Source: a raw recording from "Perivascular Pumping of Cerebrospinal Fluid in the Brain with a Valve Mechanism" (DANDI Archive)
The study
The authors imaged penetrating branches of the middle cerebral artery in living mice by two-photon microscopy, at two depths (0 and 100 µm), while puffing air on the whiskers to study functional hyperemia, the blood-flow response to neural activity. They ask how arterial wall motion could move cerebrospinal fluid along the spaces around these vessels.

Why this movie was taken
It is one of many recordings in the collection, not chosen for what it shows, and it may be uneventful. It shows the cerebral cortex of a male C57BL/6JRj mouse, 104 days old, at the upper plane (0 µm). FITC dye in the blood makes vessel lumens bright, so their width reports vessel diameter; the vessel wall and surrounding fluid are not labelled. There is one grayscale panel: the round profile near the centre is the penetrating artery in cross-section, with other vessels around it. Baseline 0 to 30 s; air puffs 30 to 60 s (protocol timing); no stimulus 60 to about 91 s. Each of the 180 frames averages 30 raw frames (0.5 s), so heartbeat pulsation is not resolved. Contrast is fixed; motion and bleaching are not corrected. Scale is not recorded, the picture may be rotated or mirrored, and comb-like edges are a scan artefact.

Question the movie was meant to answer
Does the width of the penetrating artery's lumen change during or after whisker stimulation and, if so, how and when?

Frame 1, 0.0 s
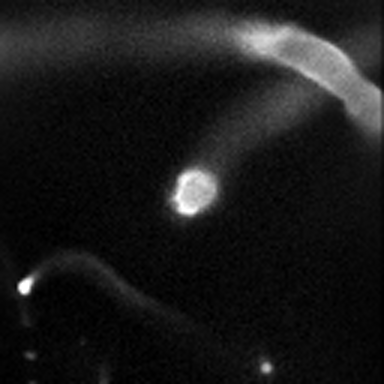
The penetrating artery carries blood from the pial network on the brain surface down into the cortex, and smooth muscle around its lumen sets how much flows. Here it crosses the focal plane as a compact, slightly irregular round lumen. A blurred segment runs from it toward the large surface vessel, probably the out-of-focus stretch through which the artery arrives before diving, though one frame cannot prove that they join. FITC is dissolved in plasma and excluded from red cells, so the brighter rim and dimmer core of the artery and the large vessel fit red cells crowding the centre of the stream with a plasma-rich layer along the wall. The finer vessels further away are probably small arterioles, venules or capillaries passing through the plane.

When whisker input activates barrel cortex, neurons and astrocytes release signals that, in other work, relax arterial muscle within a second or so, widening the lumen. An outward-moving wall could squeeze the unlabelled fluid space around it, which is the study's interest. At this moment, before any puff, the artery is open and perfused at its resting tone. This single frame sets the reference width; it cannot show spontaneous vasomotion, which the rest of the baseline must reveal.

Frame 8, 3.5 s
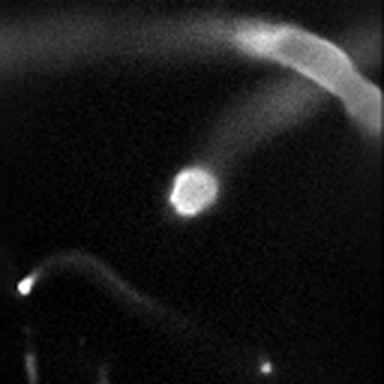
The penetrating artery relaxes while the animal is still unstimulated. Its lumen stays near its starting size for about 2 s, then widens steadily and is about 6% wider by 3.5 s, with no sign yet of levelling off, and the small indentation in its rim has smoothed into a rounder outline. The large surface vessel shows no matching rise, and neighbouring vessels hold their places, so neither movement of the field nor a large depth shift explains it. Smooth muscle in cortical arteries is known to change tone spontaneously, through slow vasomotion or through ongoing neural activity and arousal. In the other recordings examined from this dataset the artery also widens in its first seconds, so arousal as imaging begins is a possible cause, though a guess. It cannot be a response to the puffs, and the baseline must be treated as a range, not one width.

In a fine capillary near the edge of the field, a plasma-filled stretch and a small plasma remnant ahead of it advance toward the bright neighbouring vessel, quickly at first and then ever more slowly. Blood cells, which exclude the dye, are probably creeping along with them and coming to a near halt.

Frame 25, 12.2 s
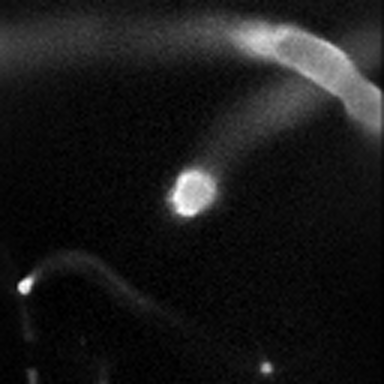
The penetrating artery completes a spontaneous widening and then gives most of it back, so its muscle relaxes and regains tone within about 10 s. The lumen peaks near 4.6 s, about 7% wider than at the start, stays close to that until 7 to 8 s, then narrows smoothly by about 6% to 12.2 s, with its outline a little less round. The large surface vessel shows no matching rise and fall. With no puff yet, this fits the vasomotion known in cortical arteries, or a passing arousal, but one cycle does not establish a rhythm. The swing is about ten times the frame-to-frame flicker, so it is a real change in the imaged lumen, and a stimulus response must be judged against it.

In the fine capillary, the plasma-filled stretches are rearranged abruptly between about 4 and 6 s and then barely move. Cells in normal flow would blur together within each half-second average, so a dark gap that stays put for seconds suggests that blood cells have stalled or are creeping, as happens transiently in some cortical capillaries. A stretch of vessel leaving the focal plane is the alternative.

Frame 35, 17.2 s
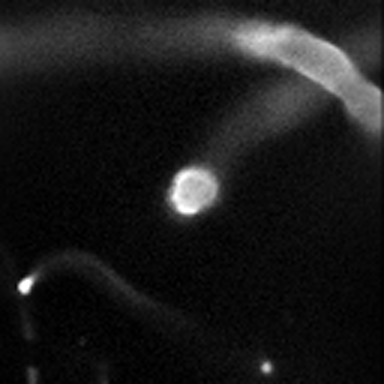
The penetrating artery relaxes again without any stimulus. Its lumen drifts about 1% narrower until 14.7 s, then widens by almost 6% in about 2.5 s to 17.2 s and regains a rounder outline. The large surface vessel shows no such rise, so the change seems confined to this artery. A second widening, peaking about 12 s after the first, strengthens the case for slow vasomotion, known in cortical arteries at around 0.1 Hz, although two rises cannot establish a rhythm.

The artery expands mainly toward its probable feeding segment and to one flank, while the wall facing away from that segment hardly moves. The lumen's centre therefore shifts although the neighbouring small vessels hold their positions. Uneven muscle or tethering would produce this, and it would displace fluid on one side; a sloping stretch sampled at a slightly different depth could add to it.

The dark gap in the fine capillary persists, which still fits very slow or stalled cells, or a stretch lying out of focus.

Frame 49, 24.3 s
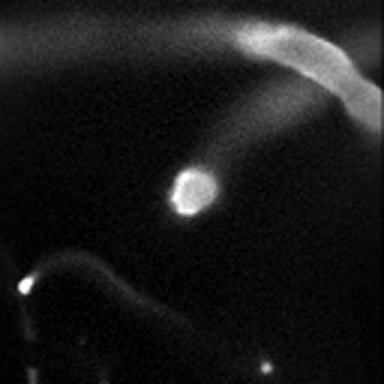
The penetrating artery slowly regains tone, still with no stimulus. From its peak at 17 s the lumen narrows by about 3% by 24.3 s, gradually rather than in one step, with a slightly more angular outline at the end. The rise before it took about 2.5 s, so this artery relaxes quickly and contracts back slowly. That fast-rise, slow-return shape fits a discrete relaxation of the muscle better than a smooth oscillation. No new rise follows in these seconds, so they do not strengthen the case for a regular 0.1 Hz rhythm. Small depth changes along a sloping vessel cannot be excluded.

The large surface vessel shows no matching change. The capillary's dark gap has now kept its place for nearly 20 s, with almost no creep in this interval, which favours a true stall or a stretch of capillary lying outside the focal plane.

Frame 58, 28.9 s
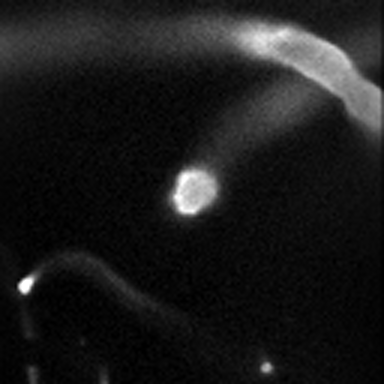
The penetrating artery settles to a quiet resting tone by the last second before the puffs are due. Its lumen narrows by only about 1.5%, completing the slow return from the widening at 17 s, and keeps the same slightly angular outline; the large surface vessel shows no sustained change. No third widening has followed, so the baseline fits irregular changes in muscle tone better than a regular 0.1 Hz cycle. A puff response should therefore start from a stable lumen, but the artery has already shown that it can widen by 6 to 7% unprompted, so size alone will not identify a response; its timing must do so.

The dark gap in the fine capillary stays in place, still fitting a stall or an out-of-focus stretch. A second small vessel near the same edge brightens, fades and brightens again over these seconds, probably from uneven blood-cell traffic, although small depth changes are also possible.

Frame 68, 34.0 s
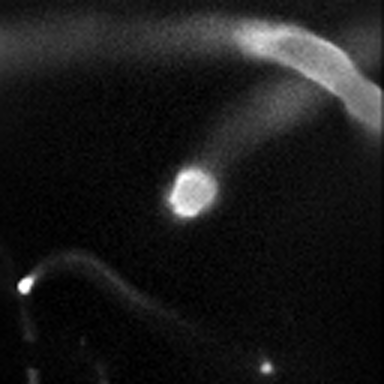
The penetrating artery begins to relax about 3 s after the puffs are due to start. Its lumen stays at resting width until about 32.5 s, hardly grows by 32.9 s, then widens sharply and is about 5.5% wider by 34 s. Most of the outward movement is in the wall facing away from the probable feeding segment, while the opposite wall moves slightly inward. Neighbouring small vessels hold their positions, so the field has not shifted; the artery is probably pushing unevenly on the fluid around it, although a tilted vessel could exaggerate the asymmetry. The large surface vessel shows no comparable jump.

The timing fits smooth muscle relaxing to signals from activated cortex. The gain is no larger than the spontaneous rises seen before the puffs, so this trial alone cannot prove a cause. But the artery also widens within the same few seconds of the scheduled onset in two other recordings from this mouse and in single recordings from two other mice, which makes functional hyperemia probable. In other work, single responses of penetrating arterioles are likewise often small beside baseline fluctuations (PMC8270975).

The capillary's dark gap persists.

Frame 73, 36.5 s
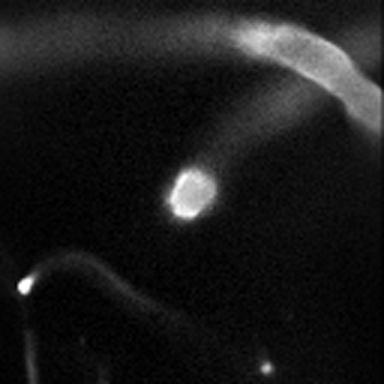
The penetrating artery reaches the peak of its relaxation. Its lumen widens for another half second, stands about 7% above its pre-puff width from 34.5 to 36 s, and has started to narrow slightly by 36.5 s. The wall facing away from the probable feeding segment holds nearly all of the gain. A peak about 5 s after the scheduled puff onset suits a functional hyperemia that rises fast, and it is close to the average of about 8% reported for penetrating arterioles after whisker stimulation (PMC8270975). It only matches the largest spontaneous rise in the baseline, though, so timing rather than size supports the link.

The fine capillary changes too. Its dark gap, fixed for about 30 s, persists at 36.0 s and is filled with plasma dye by 36.5 s, while the stretch toward the bright neighbouring vessel dims. The nearby small vessels keep their sharpness, so a focus change is unlikely. The gap was therefore more likely stalled blood cells, which have now moved, than an out-of-focus stretch. Greater perfusion pressure from upstream dilation might have dislodged them, but no release accompanied the widening at 17 s, so one event could be coincidence.

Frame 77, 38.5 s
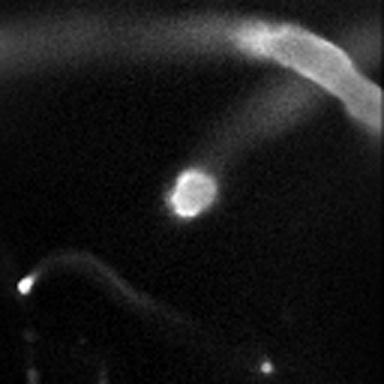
The penetrating artery regains tone while the puffs are still scheduled. Its lumen narrows steadily by about 3% between 36.5 and 38.5 s, giving up roughly half of its recent widening, so the dilation is a transient rather than a plateau. The wall facing away from the probable feeding segment, which moved outward most, now draws in and shows a small indentation, while the opposite wall stays still. Muscle on that side is probably contracting again, although an irregular lumen sampled at a slightly different depth could add to the change. The large surface vessel does not narrow with it.

In the fine capillary, the plasma-filled stretch lasts until 37.0 s, breaks up at 37.5 s and is reduced to two short, faint remnants by 38.5 s. Blood cells are probably advancing into the lumen, which supports the release of a stall, although cells that still show as separate gaps must be moving slowly or intermittently. Neighbouring vessels stay steady, making a general focus shift unlikely.

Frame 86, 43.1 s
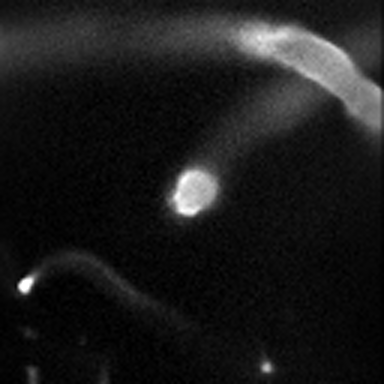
The penetrating artery completes its return to pre-puff tone about 10 s after the scheduled start and stays there while the puffs should still be running. Its lumen loses another 2% by about 40.5 s, back to its width just before the puffs, and then holds it to 43.1 s. The wall facing away from the probable feeding segment keeps drawing in while the opposite wall moves out slightly, so the artery also settles back toward the feeding segment after its one-sided expansion. Fluid beside the vessel would be drawn back mainly on that side. The dilation therefore lasted some 7 s. A strong, sustained functional hyperemia is not evident at this plane, but an early transient that fades during continued stimulation fits. The large surface vessel is unchanged.

In the fine capillary, the two short plasma-filled remnants stay nearly in place for over 4 s, separated by a dark gap. Blood cells have probably stalled again, so the earlier release looks like a brief shift rather than restored flow.

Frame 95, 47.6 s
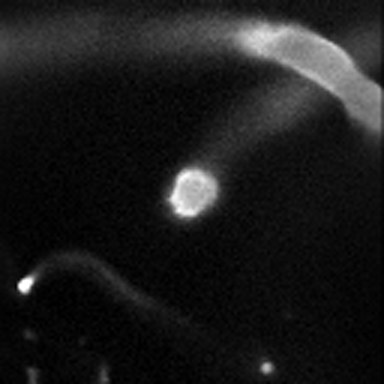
The penetrating artery relaxes again about 16 s into the scheduled puffs. Its lumen holds its resting width until about 45 s, begins to widen by 46 s and is about 6% wider by 47.6 s. The wall facing away from the probable feeding segment does much of the moving, as at 34 s, while the opposite wall stays nearly still. Falling muscle tone fits this, and the one-sided motion would displace fluid mainly along that side. A second rise from a fully recovered lumen shows tone fluctuating, possibly driven by whisker input, rather than a single sustained dilation; its size still overlaps the spontaneous range. The large surface vessel shows no such step.

A second small vessel near the edge of the field fills with plasma dye abruptly at about 44 s, before the artery starts to widen, and the bright stretch then stays put. Its blood cells have probably moved on and left a slow or stalled plasma column. The fine capillary's two plasma-filled remnants and the gap between them stay in place, so its cells are probably still stalled.

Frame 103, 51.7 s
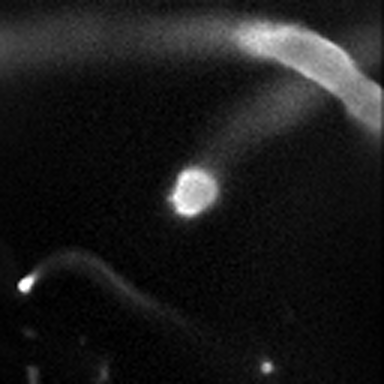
The penetrating artery peaks in its second relaxation during the scheduled puffs and then regains tone. Its lumen reaches its widest near 48 s, about 7% above its width before this rise, stays close to that until about 49.5 s, and has lost roughly half the gain by 51.7 s. The wall facing away from the probable feeding segment draws in and leaves a small bump standing out. The same course as after 34 s, a rise of about 2 s, a peak of 1 to 2 s and a slower return, suggests that the muscle repeats a stereotyped relaxation. Whisker input may favour it, but similar ones occurred before the puffs.

The large surface vessel does not rise and fall with it. The fine capillary's remnants stay in place through this dilation, still fitting a stall, so arterial widening does not by itself release those cells. In the second small vessel the bright plasma stretch also persists, and from about 50 s a dark stretch begins to enter from the edge of the field, probably blood cells creeping in behind it.

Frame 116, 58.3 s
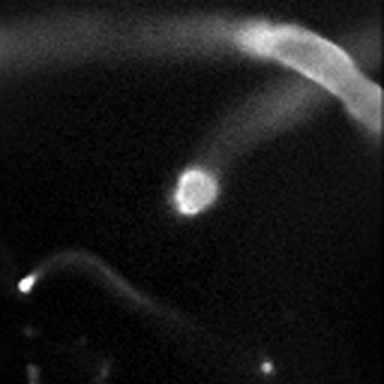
The penetrating artery steadily regains tone before the puffs are scheduled to end. Its lumen narrows throughout the interval, by about 5% in all, and by 58.3 s it is about 2% narrower than just before the puffs. The wall facing away from the probable feeding segment does most of the moving, its small bump flattening. Contraction of the muscle fits, and would give back fluid space there. Because the lumen falls below its resting width while stimulation should still be running, a sustained functional hyperemia is not supported; a transient response followed by constriction, or drifting tone, fits better.

The feeding segment becomes somewhat easier to trace toward the artery, opposite to the lumen's change, but it is too blurred to measure and a slight depth change could explain it. The large surface vessel does not narrow with the artery.

The fine capillary's plasma-filled remnants barely move, still fitting a stall. In the second small vessel the dark stretch advances a little further from the edge of the field behind the bright plasma, as very slowly creeping cells would.

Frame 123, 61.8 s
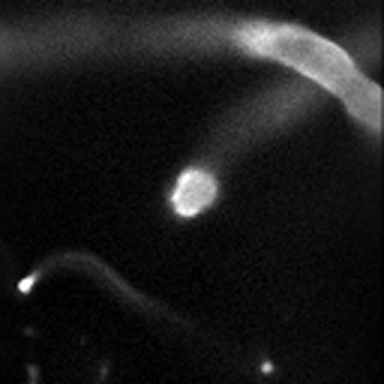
The penetrating artery reaches its narrowest and then relaxes again, just after the puffs are due to stop. Its lumen narrows a further 1% or so to a minimum near 59.3 s, stays there until about 60.8 s, then widens quickly; by 61.8 s it is about 4% wider than at 58.3 s and still rising. The wall facing away from the probable feeding segment again does most of the moving, forming a low bulge, so fluid would be pushed mainly on that side. The large surface vessel shows no such rise.

A response to the puffs ending is possible, because the rise starts about 1 s after the scheduled stop. Arteries in two other mice also widen near that time, but two other recordings from this mouse show no such rise, so the link is weak. Rapid widenings have now begun near 2, 15, 33, 46 and 61 s, some 13 to 17 s apart both with and without puffs. That fits slow vasomotion of roughly 0.07 Hz as well, perhaps nudged in timing by the stimulus. The fine capillary's remnants stay put, still fitting a stall.

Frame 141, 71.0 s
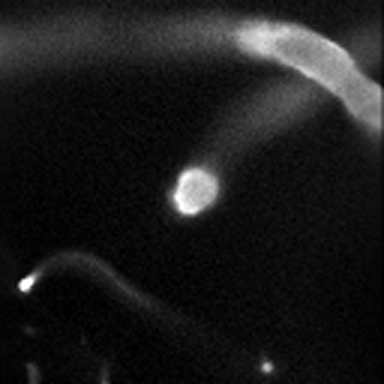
The penetrating artery completes its latest relaxation and then slowly regains tone after the puffs are due to end. Its lumen widens by another 3% to a peak near 62.8 s, about 8% above the minimum near 59 s, stays close to that until about 65 s, and narrows by almost 4% by 71 s. The low bulge in the wall facing away from the probable feeding segment flattens and the opposite wall moves out slightly, so the lumen's centre settles back toward the feeding segment as it narrows. This is the same fast rise and slow return as in the earlier widenings, with and without puffs. It is a distinct dilation after stimulation, although one trial cannot say whether the ending of the puffs caused it. Another widening near 74 to 78 s would support slow vasomotion.

The second small vessel loses its long-standing plasma stretch abruptly at about 63 s, so its blood cells have moved again. The large surface vessel does not rise and fall with the artery, and the fine capillary's remnants stay in place, still fitting a stall.

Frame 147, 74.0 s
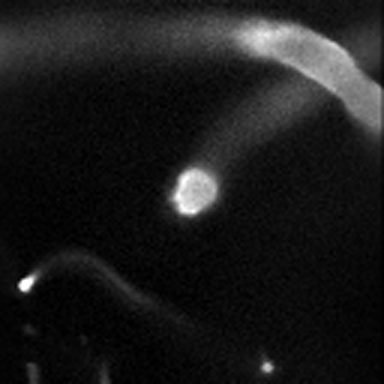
The penetrating artery holds its tone about 14 s after the puffs are due to end. Its lumen keeps its width to within frame-to-frame flicker, and only a small indentation returns in the wall facing away from the probable feeding segment. The widening predicted for about 74 to 78 s has not begun by 74 s, so these frames neither support nor exclude slow vasomotion, and they show no late dilation after stimulation.

The feeding segment becomes somewhat easier to trace toward the artery, mainly from about 72.5 s. It may be filling a wider lumen as its muscle relaxes, but its borders are too blurred to measure. The faint curved vessel also changes slightly in visibility along its length, so a small depth change is at least as likely. The large surface vessel keeps its width, and the fine capillary's plasma-filled remnants stay in place, still fitting a stall.

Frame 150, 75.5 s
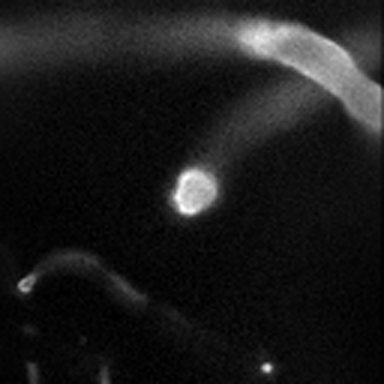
The small curved vessel beside the penetrating artery is now carrying uneven, slow blood-cell traffic, after passing a nearly even plasma signal until 74 s. Its bright end is filled with plasma dye at 74.0 s, shows a dim core inside a bright rim at 74.5 s, fills again at 75.0 s and regains a darker core at 75.5 s. Red cells, which exclude FITC, would produce that core as they pass, and a plasma-rich stretch would fill it. The fainter length of the vessel also breaks into brighter and dimmer stretches, and by 75.5 s its brighter stretch ends abruptly. An edge that sharp in a half-second average suggests that cells are nearly halted there.

The artery, the capillary's stalled remnants and the neighbouring small vessels stay steady, so a focus change is unlikely.

The artery holds its width to within flicker, and its wall smooths only slightly. The predicted widening has not begun by 75.5 s, though its window remains open.

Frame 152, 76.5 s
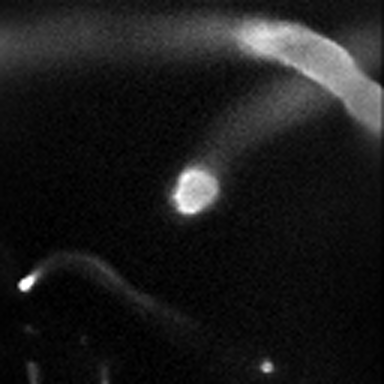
The small curved vessel probably clears the blood cells that had nearly halted in it. At its bright end, a dim core inside a plasma rim persists through 76.0 s, then plasma dye fills the whole profile by 76.5 s, as expected if one or a few dye-excluding cells paused for up to a second and then moved on. Along the fainter length, the abrupt edge seen at 75.5 s softens by 76.0 s and is gone by 76.5 s, leaving a thinner, more even and continuous signal. Flow there is therefore intermittent rather than blocked, although its direction cannot be read from these few half-second steps.

The penetrating artery does not change its tone: its lumen has the same width at 76.5 s as at 75.5 s, with only a slightly more angular outline, so the predicted vasomotion widening has still not begun. The large surface vessel keeps its width, and the fine capillary's remnants stay in place, still fitting a stall.

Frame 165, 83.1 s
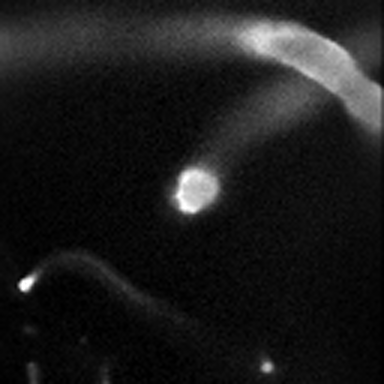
Blood cells again travel intermittently through the small curved vessel, and they now move toward its bright end. A dark gap interrupts the plasma signal from 77.0 s and creeps a short way toward the bright end until about 79.6 s, when that stretch refills. A second dim stretch further along follows in the same direction, crossing the place where the signal drops off abruptly at 80.1 s. Over 77 to 80 s the small round vessel at the far end, probably the same vessel turning out of the plane, dims to about half, as if cells crowd its lumen too. From 81.1 s the signal is thin and continuous. The gaps are probably clusters of red cells, or a larger white cell with red cells queued behind it, that nearly halt for two to three seconds and then move on. The steady artery and neighbours argue against a focus change.

The penetrating artery loses 1 to 2% of its width and shifts slightly toward its probable feeding segment, with a slightly deeper indentation on the opposite side by 83.1 s. The widening predicted for 74 to 78 s never came, so a regular 0.07 Hz rhythm is unlikely; irregular changes in tone fit better. The fine capillary's remnants stay put, still fitting a stall.

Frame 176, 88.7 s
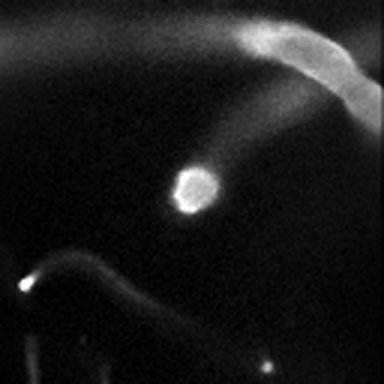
Blood cells in the fine capillary move again after roughly 45 s of near-standstill. The two plasma-filled remnants begin to slide toward the bright neighbouring vessel by about 84 s. By 85.1 s plasma dye forms a thin, nearly continuous column, and from about 86 s a single longer stretch remains, with the part toward the bright neighbouring vessel dark. The cells holding the gap have probably moved on, and others may now occupy the dark part. Neighbouring small vessels stay sharp, so a focus change is unlikely. This second release supports intermittent stalling rather than permanent blockage.

The penetrating artery relaxes slightly, but only afterwards: its lumen is still near its narrow resting width at 85.7 s, then widens to about 3.5% above its 83.1 s width by 87.7 s and stays there. The large surface vessel shows no matching rise. Some 26 s after the puffs are due to end, this is probably spontaneous drift in tone, and it is about half the size of the widenings during stimulation. Because the capillary's cells moved before the lumen at this plane widened, local arterial dilation did not trigger this release.

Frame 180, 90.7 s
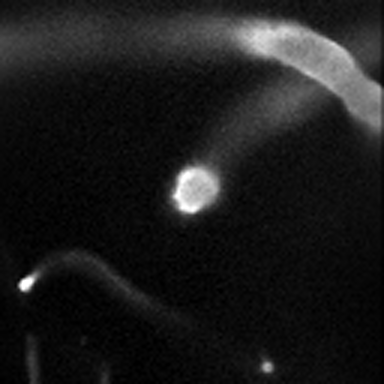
The penetrating artery ends the recording close to the width it had at 88.7 s, about 30 s after the puffs are due to stop. Its muscle holds tone to within frame-to-frame flicker, and the wall facing away from the probable feeding segment again shows a small notch.

Over the whole recording, the lumen moved through a range of about 10%, in rapid widenings of 6 to 8% that each took roughly 2 s and faded over 5 to 12 s: two before the puffs, two during them and one just after. The widening that peaked near 35 s is as large as the spontaneous ones, so this trial alone does not prove functional hyperemia. But arteries in the other recordings examined also widen within a few seconds of the scheduled onset, so a brief whisker response is probable. No sustained dilation accompanies the 30 s of puffs: by 58 s the lumen was below its pre-puff width.

The fine capillary's single plasma-filled stretch stays in place after its brief release, so its blood cells have probably slowed or stalled again. The small curved vessel shows no new gap.

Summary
The penetrating artery feeds the cortex from the surface network, and the tone of its smooth muscle sets lumen width. FITC plasma fills the lumen, with a dimmer core where red cells probably crowd. The lumen repeatedly widens in about 2 s and narrows over 5 to 12 s. Before the puffs it widened by about 7%, peaking near 4.6 s, and by about 6%, peaking near 17 s, then settled by 28 s. During scheduled puffs it widened by about 7%, peaking at 34.5 to 35.5 s, returned to its pre-puff width by about 40.5 s, widened again by about 7% to a peak near 48 s, and narrowed to its minimum near 59 s. It widened by about 8% to 62.8 s, narrowed slowly to 83 s and rose by about 3.5% by 88 s. The large surface vessel broadened slowly by a few percent but did not follow these rises and falls.

In a fine capillary, a dark gap stayed nearly fixed from about 6 to 36 s, filled with dye, then gave way to a second near-standstill from 38.5 to about 84 s and a new arrangement from 86 s. Blood cells probably stalled there, since neighbouring vessels stayed sharp. A second small vessel held a bright plasma stretch from 44 to 63 s.

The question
Yes, the lumen's width changes, and a brief whisker response is probable but not proven by this trial. From about 33 s, some 3 s after the scheduled onset, the artery widens by about 7%, peaks near 35 s and is back by about 40.5 s although puffs should continue. A second widening peaks near 48 s, and a third begins about 1 s after the scheduled end and peaks at 62.8 s; there is no sustained dilation. Spontaneous rises of 6 to 7% occur before the puffs, so size alone does not separate response from drift. Timing helps: in all five recordings measured, from three mice, the artery widened within a few seconds of the scheduled onset, most strongly (peaking about 19% above its baseline mean) at 100 µm in this same mouse. The later widenings vary in time between recordings. In other work, whisker responses of penetrating arterioles average about 8% and are often small beside baseline fluctuations (PMC8270975). Averaged trials with recorded puff times are needed.

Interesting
First, the fine capillary holds nearly fixed dark gaps for about 30 and 45 s (28.9, 47.6 and 90.7 s). Most stalls in another mouse study lasted under 8 s (PMC10495839), so these are long; an adherent white cell is possible. I am fairly confident of stalling, though loss of a stretch from focus remains possible. The release at 36 s followed an arterial widening, but that near 84 s preceded one, and the widenings at 17, 48 and 62 s released nothing, so dilation does not simply drive release. Labelled leukocytes and fast line scans would test this.

Second, the artery's wall facing away from its probable feeding segment moves most in the widenings near 35 and 62 s, but at 17 s the artery expands toward that segment. Uneven muscle or tethering could push perivascular fluid mainly on one side. Neighbouring vessels stay put at these moments, so a shift of the field is excluded; confidence is moderate because tilt could exaggerate it. Volume imaging with labelled muscle and fluid would decide.

Third, the small curved vessel shows dim cores and gaps between 74.5 and 80.5 s, and the gaps creep toward its bright end from 77 s. Cells probably queue there and pass on. Confidence is moderate to high; line scans with labelled red cells would give speed.

